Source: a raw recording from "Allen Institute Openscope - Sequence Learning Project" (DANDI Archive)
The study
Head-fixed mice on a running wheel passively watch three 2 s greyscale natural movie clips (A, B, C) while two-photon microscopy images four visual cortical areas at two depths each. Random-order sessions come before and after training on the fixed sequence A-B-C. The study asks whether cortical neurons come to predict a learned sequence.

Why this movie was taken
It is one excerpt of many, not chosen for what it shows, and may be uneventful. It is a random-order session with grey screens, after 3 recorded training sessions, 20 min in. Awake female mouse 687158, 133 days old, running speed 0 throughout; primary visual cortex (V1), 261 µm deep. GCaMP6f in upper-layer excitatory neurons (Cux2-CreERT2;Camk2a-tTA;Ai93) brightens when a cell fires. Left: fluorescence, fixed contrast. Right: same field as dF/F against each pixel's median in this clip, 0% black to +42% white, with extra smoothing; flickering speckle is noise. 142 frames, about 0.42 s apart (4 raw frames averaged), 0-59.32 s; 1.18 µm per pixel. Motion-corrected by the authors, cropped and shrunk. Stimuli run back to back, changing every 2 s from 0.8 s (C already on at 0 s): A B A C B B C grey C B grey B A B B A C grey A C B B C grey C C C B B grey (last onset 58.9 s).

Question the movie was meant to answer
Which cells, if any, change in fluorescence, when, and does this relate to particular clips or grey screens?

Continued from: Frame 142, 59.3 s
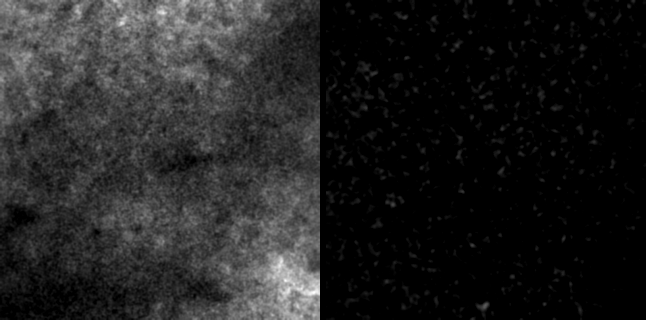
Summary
Upper-layer V1 neurons take visual input through thalamus and layer 4, together with local and feedback input. GCaMP6f reports their spiking as a fast rise in brightness and a decay over roughly a second. In this still, awake mouse, activity stayed sparse: usually a few cells were bright, and the set turned over within a second or so, within clips as well as between them. Part of this turnover was tied to the clips. Neuropil rose to a peak 1.2 to 1.6 s into B and fell at its end, rose late in C, and was 2 to 4% below its median after each of the five changes to grey; the same time courses appear in this mouse a day earlier. Grey did not silence the cells: some fired at 16.4 and 36.6 s, and three flared together within one frame at 48.0 s. One neuron near the top brightened at 50.5 s and stayed active, with one brief dip, until after 55.5 s. Resting outlines kept their place and contrast throughout, so the quiet from 5.0 to 9.3 s is not explained by blur.

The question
Yes, in part. Showings of the same clip or of grey resembled each other across the active cells more than chance would give (p about 0.001 each for A, B, C and grey, with neighbouring showings left out). The best single cases are for B. A right-side cell level with the central gap fired 0.6 to 1.3 s into 8 of 11 Bs and stayed within 7% of baseline otherwise. A cell left of centre fired about 1 to 1.6 s into 9 of 11, strongly in five (20.2, 24.0, 27.8, 42.1, 56.0 s), but also in grey (22.3 s) and C (40.0 s). A cell near the top, right of centre, fired about 1 s into roughly half of the Bs and hardly otherwise. For C, the long-firing top neuron was active at 1.6 to 1.9 s in each of the seven Cs from 16.8 s on, not the first three, and also at times in B and grey. These Bs followed A, C, grey or B, which favours clip content over the preceding item. Single-cell results do not survive correction for about 100 sites, and no cell was reliable on every showing. No single cell was securely tied to A or grey. Learned prediction cannot be tested with so few showings.

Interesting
1. B-responsive cells kept their timing but varied in strength. The left-of-centre cell was weaker in the repeat in three of four B pairs, yet the right-side cell gave its largest response in the last repeat. In V1, neurons fire stochastically within a few well-timed episodes of a movie, with gain that changes over weeks (PMC8397750), so gain variability may explain this as well as adaptation does. Confidence that timing is tied to B is moderate; confidence in adaptation is low. Compare many B-B, A-B and C-B trials, varying the gap before the repeat.

2. Three cells left of centre, two of them adjacent, fired within one frame in grey, 0.7 to 1.1 s after C ended. This could be a recurrently coupled ensemble, a delayed offset response or replay. Confidence that they fired is high; confidence in any cause is low. Test whether the group recurs in long grey periods with eye tracking, then stimulate one member holographically and look for recruitment of the others.

3. The top neuron that usually flared briefly late in C stayed active for about 5 s once C was shown three times in a row. Persistent recurrent drive, repeated late-C drive or an internal-state signal could explain it. Confidence is moderate for prolonged activity and low for its cause. Repeat C-C-C many times, compare its activity with pupil size and face movement, and record its spikes and synaptic input with targeted patching.

